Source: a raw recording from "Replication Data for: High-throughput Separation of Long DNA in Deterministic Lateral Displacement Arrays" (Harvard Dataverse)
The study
The authors drive purified, dye-stained DNA by pressure through PDMS micropillar arrays and vary DNA length, concentration and flow speed. Arrays of this kind are designed to shift large particles sideways while small ones follow the flow. There are no cells; motion is passive.

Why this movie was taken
It is one of a pressure and concentration series, at the array inlet and outlet, used to measure how DNA is spread across the channel. Here phage lambda DNA (48.5 kbp, 117 µg/mL) is mixed with a 0.25-10 kbp ladder (100 µg/mL) in 1x TE plus Pluronic, 22 °C, 1000 mbar, about 5200 µm/s in the gaps. Sample enters along one side, beside DNA-free buffer. Two panels show the same outlet region simultaneously, unregistered: left lambda (YOYO-1), right ladder (YOYO-3); sides and dyes are inferred, bleed-through uncorrected. Flow is right to left (inferred). Pillars are unstained; pitch about 18 µm, gaps 2.8 µm. Widefield, 10x, 1.6 µm/pixel; 220 frames, 51.7 ms apart, 50 ms exposure, a middle excerpt of 60 s; flow start unknown. Moving DNA is motion-blurred and apparent pattern motion may be aliased. Contrast is fixed per panel; brightness is not comparable between panels.

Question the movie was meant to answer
How are the long and short DNA each distributed across the outlet at this concentration and pressure, and is that steady over time?

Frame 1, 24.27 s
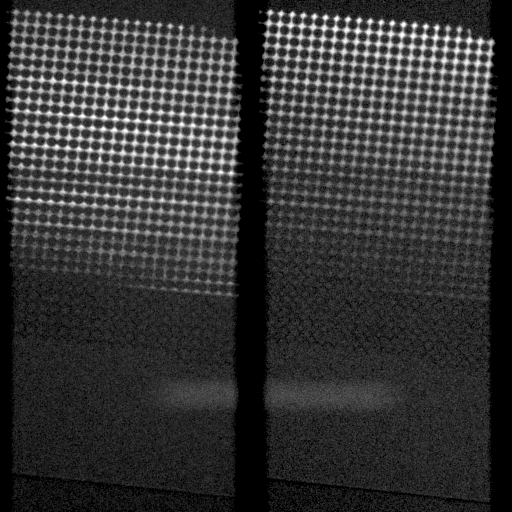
This is a passive polymer-sorting system: pressure drives dye-stained DNA through a pillar lattice beside DNA-free buffer. In displacement arrays, particles above a critical size are steered along the tilted pillar rows, while smaller ones zigzag with the mean flow. DNA is a soft coil, so its effective size depends on length, stretching and crowding. At 117 µg/mL, lambda coils should overlap, and at about 5 mm/s the gaps probably deform them faster than they relax, so the suspension may behave elastically. The experiment asks whether long and short DNA still separate under these conditions, and whether their distributions hold steady.

At this moment the two populations are partly separated and overlap widely. The ladder is most concentrated along the upper sidewall and declines gradually into the channel, as expected if short fragments stay near their entry side, probably this wall. Lambda peaks several rows further in and reaches beyond mid-channel, consistent with displacement. Its lanes are unevenly loaded, and its outermost lanes fade downstream, so the DNA–buffer boundary varies along the flow. The faint matching edge in the ladder panel could be co-transport or bleed-through. One 50 ms exposure averages over many pillars' travel and cannot establish steadiness.

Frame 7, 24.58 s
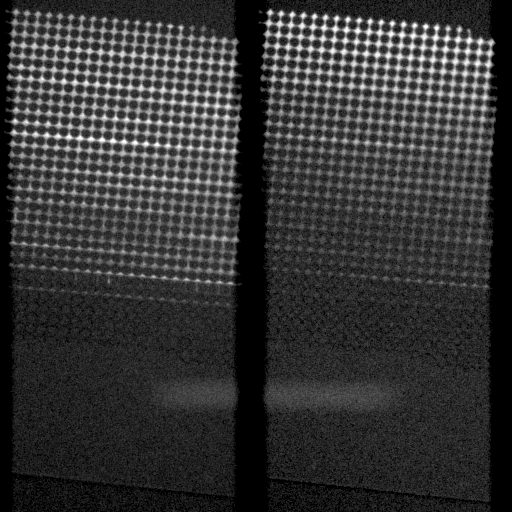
The lambda stream is reloading its lanes from frame to frame, while the ladder keeps almost the same gradient away from its sidewall. At the quoted gap speed, lambda crosses this view in roughly a tenth of a second, so these frames show successive portions of the stream, not the same molecules rearranging. The broad band of heavily loaded lambda lanes has given way to a more even spread with one dominant lane. At the buffer edge, the outermost lane that faded downstream at 24.27 s was a passing segment of supply: one exposure later it fills the downstream part of the same row and has emptied upstream, and a second segment follows about 0.15 s behind it. By 24.58 s the confined edge runs one row further in and spans the view, with a fainter lane two rows beyond it. The edge therefore flickers by a row or two without a clear drift.

Lambda is probably arriving in uneven, lane-confined streams, perhaps through elastic fluctuations of overlapping coils upstream; uneven feeding could look similar. Faint ladder stripes follow the dominant and edge lambda lanes, so co-transport or bleed-through remains open. The overall partial separation persists despite the unsteady lanes.

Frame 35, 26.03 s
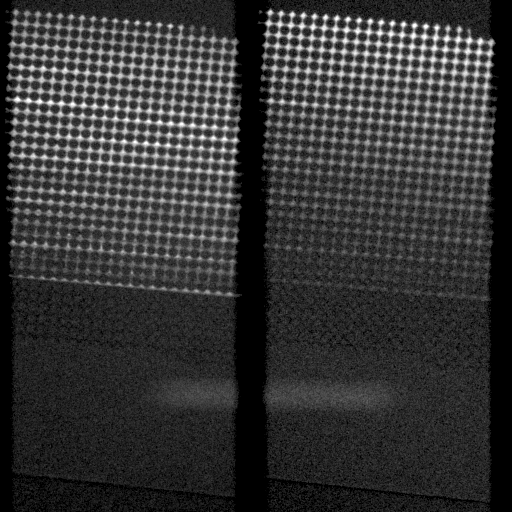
The lambda stream keeps shifting where its load is carried, while the boundary with buffer stays within about a row or two. Over this 1.4 s, the heaviest lanes lie fairly near the sidewall, then toward mid-stream and the buffer side, and finally back inward, with one intense lane and a broad loaded band beyond it. Because the DNA in view is replaced many times between these samples, this is a fluctuating upstream supply, and one outward-and-back sequence cannot establish a period or a travelling wave.

The edge changes character too: it is faint and diffuse midway, then ends as a thin lane spanning the view, one row beyond the former main edge lane. Such confinement is compatible with displaced coils holding their lane but does not prove it: with a row shift of 1/50, even flow-following DNA should change rows only once in 50 pillars, and this view spans about 21.

The ladder keeps its sidewall-weighted gradient. Its faint stripes again match strong lambda lanes, which fits bleed-through but does not exclude co-transport.

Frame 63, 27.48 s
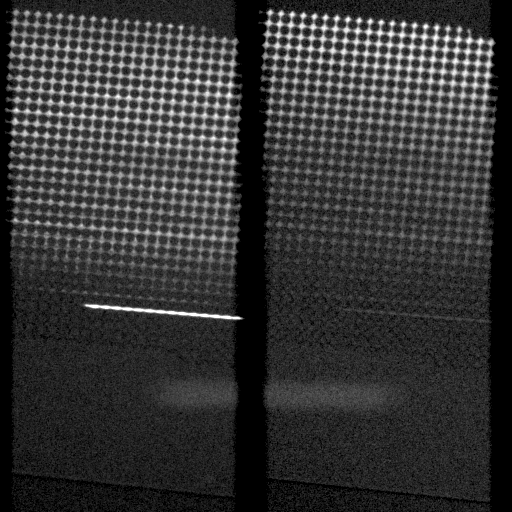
A compact, DNA-rich object, probably a lambda aggregate or entangled clump, appears in the buffer, one row beyond the faint outermost lane and about two rows beyond the edge lane at the start of this interval. It draws a single intense streak along a lane, with one sharp end and the other at the view's upstream limit. That fits an object entering during the exposure: covering roughly 250 µm within 50 ms means at least about 5 mm/s, in line with the quoted speed, though one frame cannot exclude a long strand. Lying furthest out, it fits displacement of large objects, and the same lane carried faint DNA about 0.7–0.8 s earlier.

Beforehand, the lambda edge faded, regained thin lanes and sharpened into one strong lane, and it is now diffuse again as the bulk lanes even out. Supply is still fluctuating without sustained drift. The ladder gradient holds. The streak's ladder copy is only about 6% of its lambda signal, and that is an upper limit because the lambda streak saturates, whereas edge lanes are copied at about 30%. If the clump carries YOYO-1 as lambda does, fixed bleed-through is too small to explain the edge copies, so co-transported ladder or YOYO-3 bound to lambda probably contributes.

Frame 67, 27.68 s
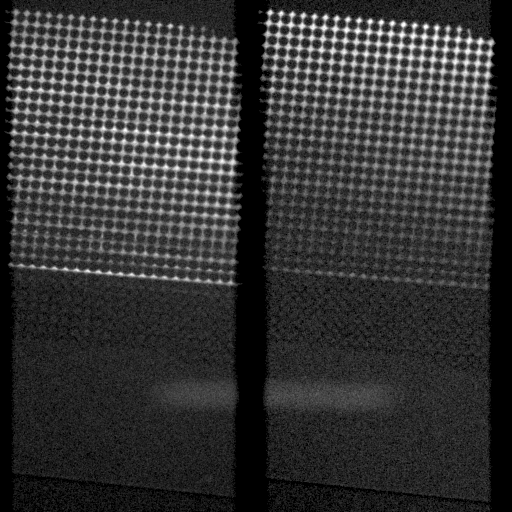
The compact object was indeed a small clump carried by the flow. On the next exposure its streak resumes almost exactly where the last one ended, in the same lane, and then it leaves downstream. This supports right-to-left flow near the quoted speed and argues against a long strand. The clump never steps between rows, which is compatible with full displacement but is not proof of it, because this stretch is shorter than the 50 pillars an undisplaced object would pass before stepping.

The lambda edge then reorganises within about 100 ms. The diffuse fringe washes out while DNA enters a lane about three rows inward of the clump's path, filling from upstream until one sharp lane spans the view. This is probably new, lane-confined supply advected through, perhaps released by elastic fluctuations upstream. Interior loading also shifts, while the ladder gradient holds.

The ladder panel copies this edge lane more than twice as strongly as it copied the much brighter clump. A fixed bleed-through fraction would not give this, so co-transported ladder or dye exchange probably contributes.

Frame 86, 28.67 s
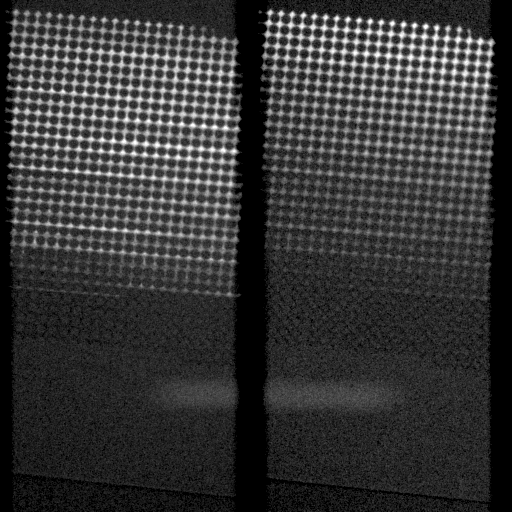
The lambda boundary splits and then partly withdraws as the upstream supply keeps fluctuating. Within about 0.3 s, the sharp edge lane is replaced by two thinner lanes, the new one a row further into buffer. Lambda then gathers toward the interior, leaving a sparse outer band that strong lanes re-enter. By the end, the well-filled edge lies about two rows inward of the earlier edge lane, while diffuse DNA reaches a row beyond that lane on the upstream side only. That wedge probably marks fresh supply arriving, so the retreat need not last.

Two small DNA objects cross the buffer meanwhile, both much fainter than the earlier clump. One enters in the clump's own row at 28.05 s and leaves on the next exposure. The other runs one row inward of that path, entering at 28.62 s and ending mid-view at 28.67 s as it leaves downstream. Compact objects therefore recur beyond the lambda edge, as expected if they are displaced furthest.

The ladder stays sidewall-weighted but extends slightly further in as interior lambda loading rises, so its gradient is not perfectly fixed. Co-transport probably contributes, since bleed-through alone appears too weak.

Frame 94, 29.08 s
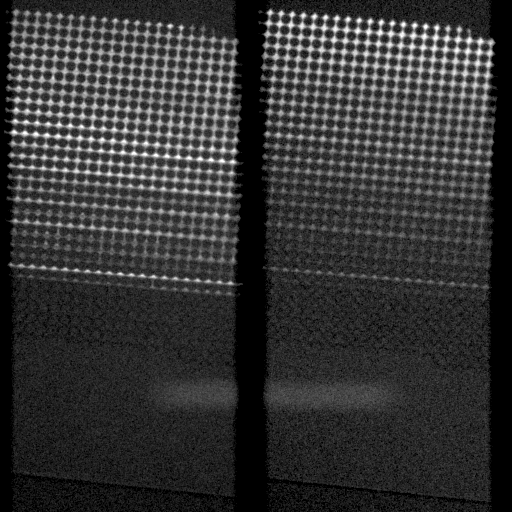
The lambda boundary pushes back out, bearing out the earlier suggestion that the upstream wedge was fresh supply. In the next exposure, the wedge's outermost lane spans the whole view, while the small object's streak is gone, consistent with its exit downstream. That lane then gives way to one a row inward, seen first only in its upstream part and then right across. By earlier row counts this is the edge lane from about 1 s ago, so the retreat was temporary. It weakens briefly, then sharpens, with faint DNA one row beyond, stronger upstream.

The filling order points to altered supply advected downstream, rather than coils crossing rows within view. The intense edge lane now borders a sparser band, so lambda does not simply thin toward buffer; displaced coils are probably arriving in a narrow stream. Interior loading swings briefly sidewallward, then back outward by a few rows.

The ladder remains sidewall-weighted and again copies the edge lane, at about a third of lambda's signal. That is well above the level the clump allows for bleed-through, so co-transport or dye exchange probably contributes.

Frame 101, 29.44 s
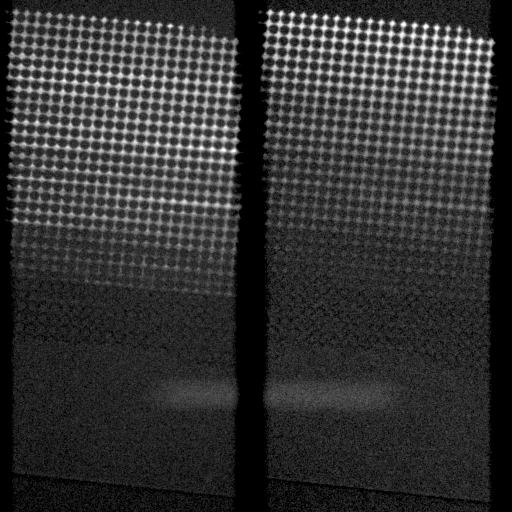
The lambda stream loses its narrow outer lane and pulls its dense load inward, the largest retreat of the boundary so far. The edge lane stays intense across the view until 29.24 s, with a second lane filling about two rows inward. At 29.29 s the edge lane has already dimmed upstream while staying intense downstream; it is weaker throughout by 29.34 s, survives mainly downstream at 29.39 s and is gone by 29.44 s, leaving the well-filled edge about four rows (roughly 70 µm) inward.

This upstream-first fading is the tail of a pulse being carried out, so the lane's upstream supply probably stopped, rather than its coils crossing four rows in view. A dilute fringe still reaches the row just outside the lost lane, mainly upstream, and lights the gaps between rows as well as the lanes. That DNA may be less tightly confined, or may be fresh supply arriving. Interior loading becomes broader, with lanes brightening from upstream.

The ladder keeps its sidewall-weighted gradient, but its copy of the edge lane disappears along with lambda's. Bleed-through and co-transport both predict this.

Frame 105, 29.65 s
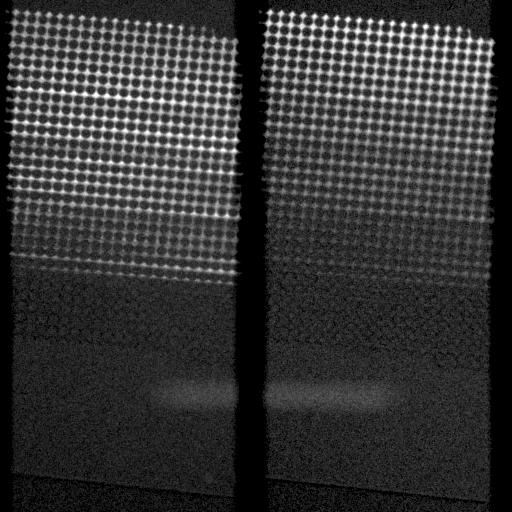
The lambda stream passes a brief pulse along its outermost row, then rebuilds a confined edge two rows further in. The faint outer lane, present mainly upstream at 29.44 s, spans the view by 29.50 s and survives only downstream at 29.55 s. That head-then-tail order means part of the dilute fringe was indeed fresh supply, lasting only about 0.1 s. A new edge lane then fills from upstream at 29.60 s and crosses the view by 29.65 s, with a thinner lane one row beyond it.

The well-filled interior meanwhile withdraws a further two or three rows and breaks into several intense lanes, leaving a sparse band about four rows wide before the new edge lane. Lambda is therefore split into a main body and a narrow outer stream. This is probably intermittent release upstream, perhaps by elastic fluctuations, since uneven feeding could look similar.

The ladder keeps its sidewall gradient and faintly copies both outer lanes and the interior edge, which co-transport or YOYO-3 on lambda explains better than bleed-through alone.

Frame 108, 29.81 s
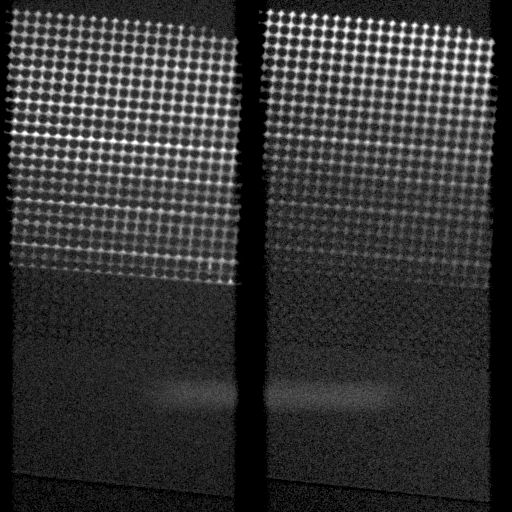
The split between lambda's main body and its narrow outer stream begins to close, so it was only a passing gap in supply. DNA re-enters the sparse band more strongly on its upstream side and lights the spaces between rows as well as the lanes, as expected of less confined DNA. Meanwhile a lane fills one row inward of the edge lane by 29.70 s and persists, while the former edge lane fades by 29.81 s. The outermost thin lane keeps its row, so supply is redistributed without moving the boundary.

Near the upstream end, a short bright segment bridges the two outer lanes between the same pillars at 29.75 and 29.81 s. Free DNA would have moved on, so this is probably DNA briefly held on a pillar or slowed between pillars, though repeated crossings there are possible.

Several intense interior lanes give way to one dominant lane, and loading sidewallward evens out. The ladder gradient holds, again with a copy of the dominant lambda lane.

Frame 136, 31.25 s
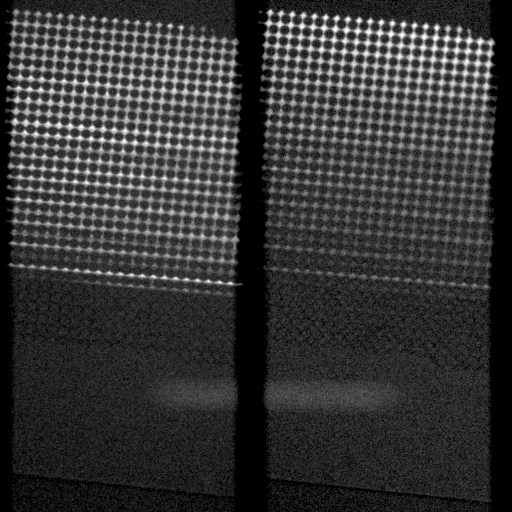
Lambda's main body rejoins its outer edge, and the narrow edge stream stops, jumps out a row for a moment, then restarts in its former row. The outermost lane of 29.81 s persists through 30.53 s, weakening at times, with faint DNA coming and going one to two rows beyond. By 30.79 s it has dissolved into a diffuse fringe that lights the spaces between rows and reaches furthest upstream. A sharp lane then spans the view one row further out at 30.89 s and is already leaving downstream 50 ms later. An upstream wedge follows, and by 31.25 s an intense lane spans the view in the former row, with a thinner one beyond, stronger upstream.

Each sample shows fresh DNA, so displaced coils are probably resupplied intermittently along a few neighbouring rows, whatever pulses the supply. The boundary therefore fluctuates without net drift.

Interior loading evens out, then sharpens into several lanes; some are now brighter downstream, probably the tail of a departing pulse. The segment bridging two lanes is gone by 30.06 s, so any pillar-held DNA was held only briefly. The ladder gradient holds, again with a copy of the edge lane.

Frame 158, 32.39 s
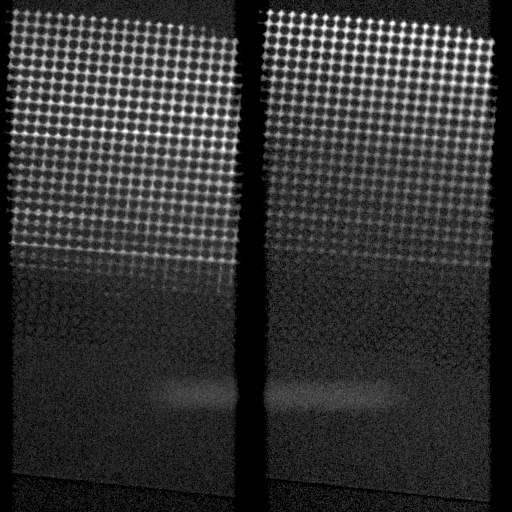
The lambda boundary moves out a row and then withdraws, because DNA supply to the edge rows keeps switching on and off while the ladder gradient holds. The edge lane of 31.25 s persists at 31.46 s, strongest downstream, but by 31.62 s the main lane lies one row further into buffer. It weakens there by 32.03 s. At 32.19 s the original row is strong again with a thinner lane outside it, yet by 32.39 s both have dissolved and the confined edge lies two rows inward of the 31.25 s lane. The edge lane thus moves among several rows and is not tied to one.

Upstream, the remaining fringe contains short segments bridging adjacent lanes between pillars. This DNA is probably crossing rows or lingering in slow wakes, less confined than displaced coils.

Interior lambda also arrives in pulses: one brightens only upstream at 31.82 s, and different lanes dominate afterwards. The ladder panel faintly copies this pulse and the edge lanes, again more strongly than bleed-through alone should allow, which points to co-transport or dye exchange.

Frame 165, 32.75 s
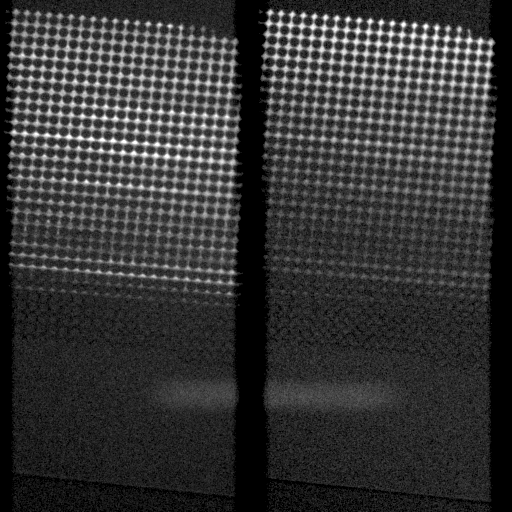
The lambda boundary moves back out two rows, reversing the last withdrawal. The confined edge lane of 32.39 s survives mainly downstream at 32.44 s, while dilute, row-crossing DNA and a thin outer lane enter from upstream. By 32.55 s that lane spans the view again, now with a broad, dilute fringe outside it, and by 32.65 s lambda runs in several confined lanes across the view, the outermost a thin one. The lane two rows out from the 32.39 s edge strengthens by 32.75 s, with only faint DNA one to two rows beyond. This is the 31.25 s row by earlier counts, so the lattice may favour it, though one return is weak evidence.

Inside, a lambda pulse brightens a mid-stream lane mainly upstream at 32.70 s and mainly downstream one exposure later. That shift is compatible with the quoted flow speed and supports advected supply over local rearrangement. A sparse band, with short segments crossing between rows, again separates the main body from the edge stream, so this split recurs.

The ladder gradient holds, with faint copies of the edge and mid-stream lambda lanes.

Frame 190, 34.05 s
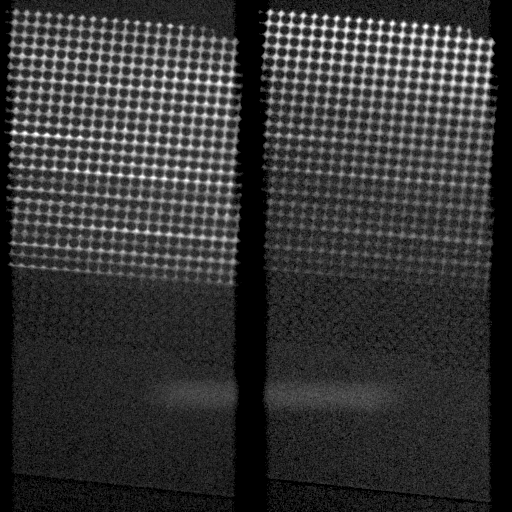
Lambda's confined edge stream keeps returning to the same row, which somewhat strengthens the idea that displaced coils are guided into a favoured path, although a recurring feed position would look the same. The 32.75 s edge lane intensifies at 32.96 s and weakens by 33.17 s. At 33.38 s it is replaced by a lane one row inward, while diffuse DNA and a short lane one row outside the old edge appear upstream. At 33.63 s the original row is loaded again, mainly downstream, with a thinner lane beyond it. It spans the view strongly at 33.84 s, then fades from its upstream end by 34.05 s, probably the tail of another pulse.

The sparse band behind the edge gains several lanes, including one brightest upstream, so the main body and edge stream are less separate. A mid-stream lane also dominates at 32.96 and again at 33.38 s, so lane reuse is not confined to the edge.

The ladder gradient holds, still with faint copies of the strongest lambda lanes.

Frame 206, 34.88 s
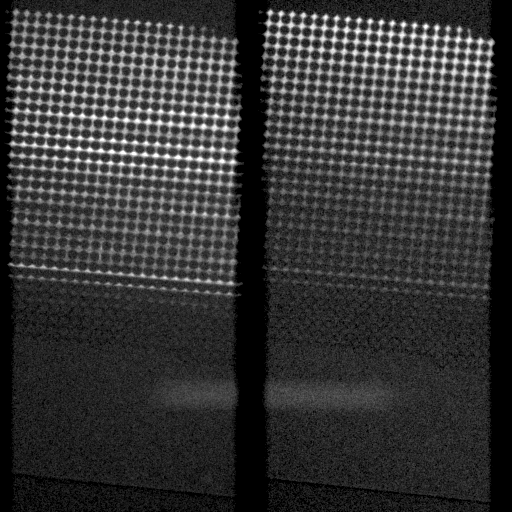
Lambda's edge stream drops out briefly, then restarts in the same row and gains a second lane outside it. By 34.20 s the 34.05 s edge lane has dissolved, confirming that its upstream fading was the tail of a pulse. The dilute DNA left behind lights the spaces between rows and is still diffuse at 34.31 s, so it is probably less confined by the lattice. By 34.46 s a sharp lane again spans the view in the original row. It appears in every later sample, spanning several transit times, and is intense at 34.88 s. Faint DNA beyond it upstream at 34.62 s precedes the outer lane that now spans the view. This return strengthens the favoured-row idea, though a recurring feed position still fits.

Inside, lambda's dense load retreats about two rows between 34.62 and 34.88 s, reopening a sparse band with row-crossing segments. The main body and edge stream thus separate again.

The ladder gradient holds; its edge copies vanish and return with lambda's, which bleed-through and co-transport both predict.

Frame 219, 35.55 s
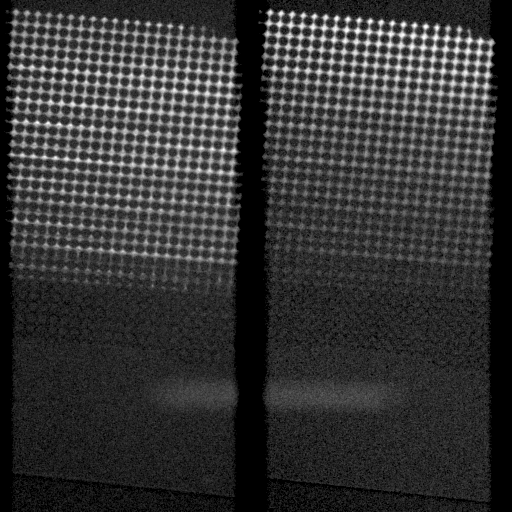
Lambda's edge supply pulses twice more and then lapses, so the confined boundary withdraws two rows while the main body spreads outward to meet it. The edge lane has weakened slightly by 35.08 s while the one outside it holds, then both become intense across the view in the same rows at 35.24 s. By 35.34 s the edge lane is nearly gone and only a thin outer one persists. A weaker pulse re-enters the edge row from upstream at 35.45 s and crosses the view at 35.50 s, yet 50 ms later it too has passed. At 35.55 s a dilute fringe remains in those rows, mainly upstream, with segments crossing between rows; this DNA is probably less confined or newly arriving.

The new edge runs in a row that was loaded mainly downstream at 34.98 s and, by earlier counts, also formed the edge at 32.39 s. Several rows are therefore reused, which weakens the idea of one favoured path and fits a stream switching among discrete lattice lanes, perhaps through upstream elastic fluctuations or uneven feeding.

Interior lambda evens out, with some lanes brighter downstream. The ladder gradient holds, and its faint copies follow the edge lanes.

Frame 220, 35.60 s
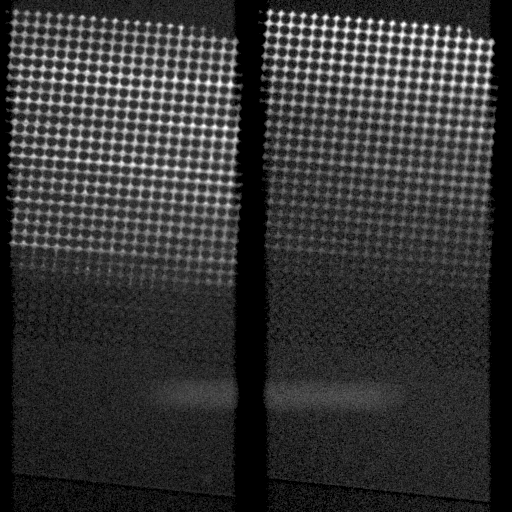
Lambda's confined edge stream loses its supply again. The edge lane that spanned the view at 35.55 s, strongest upstream, now survives only in the downstream half of the same row. Upstream, dilute DNA fills that row and the next two, lighting the spaces between pillars as well as the lanes. Downstream, the outer fringe has almost cleared. The trailing end of a narrow pulse is therefore probably passing out, followed by less confined DNA. A sharp lane giving way to a diffuse fringe has now recurred several times, as if whatever interrupts the stream upstream also loosens its confinement.

Inside, the heavy loading that lay downstream leaves, while lanes nearer the sidewall and in mid-stream brighten upstream. This change within one exposure fits a fresh pulse advected at roughly the quoted speed, not sideways rearrangement.

The ladder gradient holds, and its faint edge copy likewise remains only downstream, as expected whether co-transported ladder, dye exchange or some bleed-through supplies it.

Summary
Pressure carries stained lambda DNA and a shorter ladder passively through tilted pillar rows. Known displacement physics predicts that effectively larger particles follow the rows, while smaller ones stay with the mean flow. From 24.27 to 35.60 s the ladder kept a gradient falling away from its sidewall, to half its maximum by about the 12th lane. Lambda formed a broad plateau peaking near the 12th lane and falling to half by about the 20th, reaching past mid-channel in unevenly loaded, lane-confined streams. Its DNA was replaced many times per second and pulses reached the downstream half after the upstream half, so lane changes mostly reflect changing upstream supply.

A compact clump crossed the buffer beyond the lambda edge at 27.48–27.53 s, after which a sharp edge lane filled from upstream (27.68 s); fainter objects followed beyond the edge at 28.05 and 28.62 s. The confined edge retreated about four rows by 29.44 s. A separate outer stream re-formed by 29.65 s and rejoined the main body by 31.25 s. The edge withdrew by 32.39 s, returned by 32.75 s, dropped out and restarted around 34.2–34.5 s, and retreated at 35.34–35.60 s apart from a weak pulse at 35.50 s. Elastic fluctuations of coils near their overlap concentration (roughly 100 µg/mL, from PMC10893274) probably drive these pulses, but uneven feeding could look similar.

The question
The movie answers this partly. Ladder is concentrated along the sidewall and thins gradually inward, whereas lambda is shifted toward the buffer; they overlap widely, so separation is partial (24.27, 32.75 s). Both broad positions are stable: the mean lane position varies by about 0.25 row for lambda and 0.16 row for ladder, without visible net drift. Locally neither is steady away from the sidewall. Lambda's lanes and edge change within 50–100 ms (27.68, 29.44–29.65, 35.55–35.60 s), with single-lane loads varying by 10–20% inside and nearly 50% at the main edge lane. The ladder varies by only a few percent near its wall, but its inner lanes flicker in step with lambda. In a companion recording of the same mixture at 10 mbar, well-filled lanes varied by only about 1–4% over a similar length of passing fluid, so the unsteadiness depends on flow rate, which favours an elastic origin. Related work reports that DNA waves can improve or worsen such separations (PMC10603618). Uncertain dye crosstalk limits the reading of ladder beyond mid-channel, and unmatched panel brightness prevents comparison of amounts. About 11 s at one outlet cannot show minute-scale stability or isolate the effect of concentration.

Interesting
1. Lambda's edge stream stops and restarts in a few discrete rows, notably at 31.25, 32.75 and 34.46 s; one row held the outermost well-filled lane in about half of all frames. Displaced coils may be guided into preferred lattice lanes, or the feed may recur. Lane-holding itself is weak evidence of displacement, because the view spans about 21 pillars of a 50-pillar repeat. The reuse is clear, its cause uncertain. Simultaneous inlet and outlet recording, with dilute lambda and tracer beads as controls, would test this.

2. Sharp lanes repeatedly give way to dilute fringes with segments crossing between rows (30.79, 34.20, 35.60 s). Falling local concentration or coil stretching may loosen confinement, or DNA may linger in pillar wakes. I am moderately sure of the association and unsure of the mechanism. Sub-millisecond imaging of sparsely labelled lambda across a concentration series would separate these.

3. The ladder panel copied lambda's edge lanes at about 30–40% of their signal but the clump at no more than about 6%, an upper limit because the clump saturated the lambda panel. A fixed bleed-through fraction cannot give both, so co-transported ladder or YOYO-3 transferred to lambda probably supplies most of the edge copies, provided the clump is ordinary YOYO-1-stained DNA. My confidence is moderate. Single-dye controls, swapped dyes and covalently labelled DNA would test it.

